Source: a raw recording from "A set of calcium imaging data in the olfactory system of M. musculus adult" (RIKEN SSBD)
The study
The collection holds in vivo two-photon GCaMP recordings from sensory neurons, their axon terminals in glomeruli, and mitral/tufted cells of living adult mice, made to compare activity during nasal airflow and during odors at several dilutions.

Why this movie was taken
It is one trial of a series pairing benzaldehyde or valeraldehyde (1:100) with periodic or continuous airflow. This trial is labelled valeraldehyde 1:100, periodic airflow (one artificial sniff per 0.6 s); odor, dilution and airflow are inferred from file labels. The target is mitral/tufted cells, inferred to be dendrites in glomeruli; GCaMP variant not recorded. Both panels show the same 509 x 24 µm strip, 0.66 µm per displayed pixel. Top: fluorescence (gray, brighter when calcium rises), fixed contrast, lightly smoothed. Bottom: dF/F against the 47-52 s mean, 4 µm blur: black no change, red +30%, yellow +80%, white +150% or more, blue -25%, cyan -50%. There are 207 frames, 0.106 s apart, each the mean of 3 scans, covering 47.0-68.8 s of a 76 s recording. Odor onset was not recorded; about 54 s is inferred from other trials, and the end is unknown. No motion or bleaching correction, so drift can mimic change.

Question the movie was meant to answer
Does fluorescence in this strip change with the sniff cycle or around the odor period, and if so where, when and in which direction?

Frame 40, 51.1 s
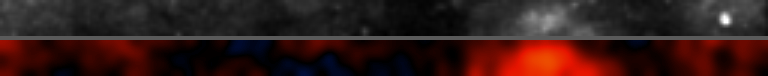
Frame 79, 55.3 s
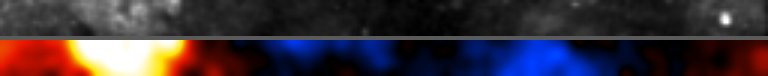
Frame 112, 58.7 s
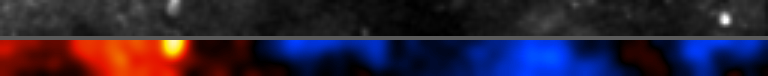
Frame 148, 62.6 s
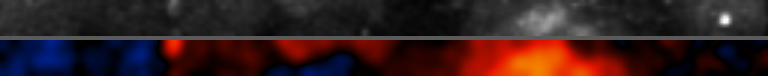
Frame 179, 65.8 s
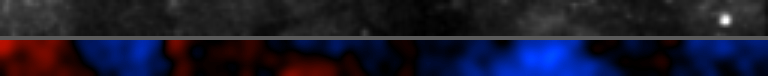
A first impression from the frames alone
The same odor appears to change sign in one tuft when the airflow pattern changes. Here valeraldehyde halves the tuft's peaks, whereas according to the notes continuous airflow with the same odor raises this tuft by about 100% in pulses. The tuft therefore can be excited in an odor trial, directly or indirectly, and weakening is not a fixed property of its receptor tuning. Periodic flow might pre-adapt mechanosensitive neurons, engage inhibition in step, or deliver less odor. The continuous-flow trial is not shown in these frames.

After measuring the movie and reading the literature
Odor's apparent sign flip partly reflects prior airflow
One patch of mouse smell-circuit dendrites seems slightly dampened by an odor after puffed air but excited by it after steady air; it pulses during the odor in both, and a third to nine tenths of the gap, depending on brightness correction, comes from what it was doing beforehand.

What could not be tested comes first: there is no odorless pulsed-air trial, no flow or concentration trace, and only one continuous valeraldehyde trial. Cause is therefore open.

Mitral/tufted dendrites in many glomeruli respond to air movement, so an odor response depends on the state it is measured from. The first reader saw one tuft reverse between two airflow conditions. The tuft is the same, registered within 0.1 px, though focus and brightness differ somewhat in trial 93. Relative to its own baseline, its mean falls to 0.87-0.88 in 2 of 2 periodic valeraldehyde trials and rises to 1.86 in 1 of 1 continuous trial. Peaks fall 17-19%, not by half.

In absolute terms the tuft pulses every 0.6 s during valeraldehyde in all three trials. Before odor it is already pulsing about 2.5-fold under periodic air and is flat under continuous air. Set against the quiet baseline, the periodic odor pulses would count as a rise in 2 of 2 trials, corrected for brightness or not (1.14-1.77). The apparent decrease thus depends on the baseline.

The converse is weaker. Set against periodic baselines, trial 93's odor response remains a rise without correction (1.29, 1.41), and becomes 0.91-1.11 with six corrections, none neutral. The share of the gap due to baseline is 36-48% uncorrected and 69-94% corrected. Benzaldehyde gives 69-78% in the tuft (2 continuous, 1 periodic trial), but the right-hand region does not change sign with benzaldehyde. I put 65% on baseline supplying at least half.

Are the pulses in trial 93 air or odor? On the right half their profile matches the no-odor airflow map (r=0.98; 0.94 without the tuft), which benzaldehyde does not. But the match is 0.52 over the whole strip and 0.09 over its left-middle part, and it holds equally for periodic odor trials. Two airflow-responsive left-middle regions pulse roughly 230-290 ms away from their airflow timing relative to the tuft. The right region's lag shortens from 64-70 ms to 1-6 ms with valeraldehyde in 3 of 3 trials, so odor acts there under both airflows. A mechanical share is possible (40%), not shown.

The reader's narrower claim, that this tuft can be driven in an odor trial, directly or indirectly, holds for 1 of 1 continuous valeraldehyde trial. That airflow reverses the odor's effect is not shown. Pulses 1.58-1.80x larger in 93 leave room for adaptation, dose, flow or focus.

The nearest paper opened, PMC3027679, reports that pulsed but not continuous odorless air entrains the bulb. The probable source paper could not be read. An odorless switch from steady to pulsed air, interleaved with repeats, would decide it.

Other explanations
1. Val itself excites this tuft, occluded or adapted after periodic airflow (30%). For: absolute pulses 1.58-1.80x larger in 93 (1.44-1.45x after G1-amplitude scaling); uncorrected swap stays positive. The mid and x375 regions, pulsed by air at +97/+106 and +74/+81 ms relative to the tuft in 95/94, pulse at -166 and -150 ms in 93, so 93's pulsing is not a plain copy of the airflow response. The right region's lag to the tuft (64-70 ms before odor) is 1-6 ms during Val in 3 of 3 trials, so odor acts there under both airflows. Against: the mean difference shrinks to 1.05-1.26x with corrections. Bz also raises the tuft on its first pulse (1.66-1.75x in 2 of 2 continuous trials), so an initial rise is not specific to Val.

2. Mechanical response to pulsed delivery through steady flow (40% as a contributor). For: map match, r=0.94 even excluding the tuft, not explained by baseline brightness (partial r=0.91), absent for Bz (r about 0). Against: r=0.52 over the whole strip and 0.09 over x 180-420; phases above; the same map match holds for periodic odor trials, so it does not separate air from odor; first-pulse maps under periodic flow match poorly (0.37 in 94, -0.08 in 90).

3. Dose or flow difference (20% contributor). G1's odor cycle amplitude is 1.09-1.24x larger in 93.

4. Focus, brightness or drift (35% contributor to size; under 3% for all). 93 is brighter and drifts more.

5. Different tuft (under 3%).

6. Shared inhibition: post-odor dip in 93 too (0.142 to about 0.125). Rivals can coexist.

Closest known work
PMC3027679 (opened in excerpts) is nearest: anesthetized rats, imposed nasal airflow. Same: pulsed odorless air imposes a respiratory rhythm on the bulb, continuous flow does not, and M/T patterns depend on flow rate. Differs: electrophysiology; the excerpts read show no comparison of one tuft's odor response across pulsed and continuous airflow. Left as new: only the within-tuft description here, one continuous Val trial, with the baseline accounting.

PMC13116878 (opened in excerpts): cites Iwata 2017 for airflow-responsive mitral-cell dendrites in 80% of glomeruli; its own data are basal activity maps.

PMC7378796 (opened in excerpts): sniff-locking of OSNs and M/T cells, including GCaMP; varies brain state, not carrier flow.

PMC3398873, PMC4585128: abstracts only, on sniff frequency/flow and habituation.

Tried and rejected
Different region: rejected. Saturation in the tuft and repeated frames: none. Detector offset: subtraction leaves the sign difference. Halved peaks: rejected. Dose alone: G1 amplitude differs 1.09-1.24x, too little for the uncorrected tuft difference. Pure baseline artefact: not established, the uncorrected swap leaves 1.29-1.41. Purely mechanical pulses across the strip: contradicted by mid/x375 phases. My earlier claim that G1 is a neighbouring reference was wrong; it lies some 280 um away and responds to odor. A first trace plot failed on an indexing error and was redone. G1's lag to the tuft (74 ms in 93, 5-11 ms in 95/94) is unexplained without a flow trace.

DATA PROCESSING: display dF/F uses each trial's own 47-52 s mean, which directly creates part of the contrast. Frames average 3 scans (0.106 s, about 5.7 per cycle), blunting peaks similarly in all trials; it cannot create onset or offset. The single plane and 24 um strip mean focus differences remain possible. The excerpt omits time before 47 s, so adaptation history is unseen.

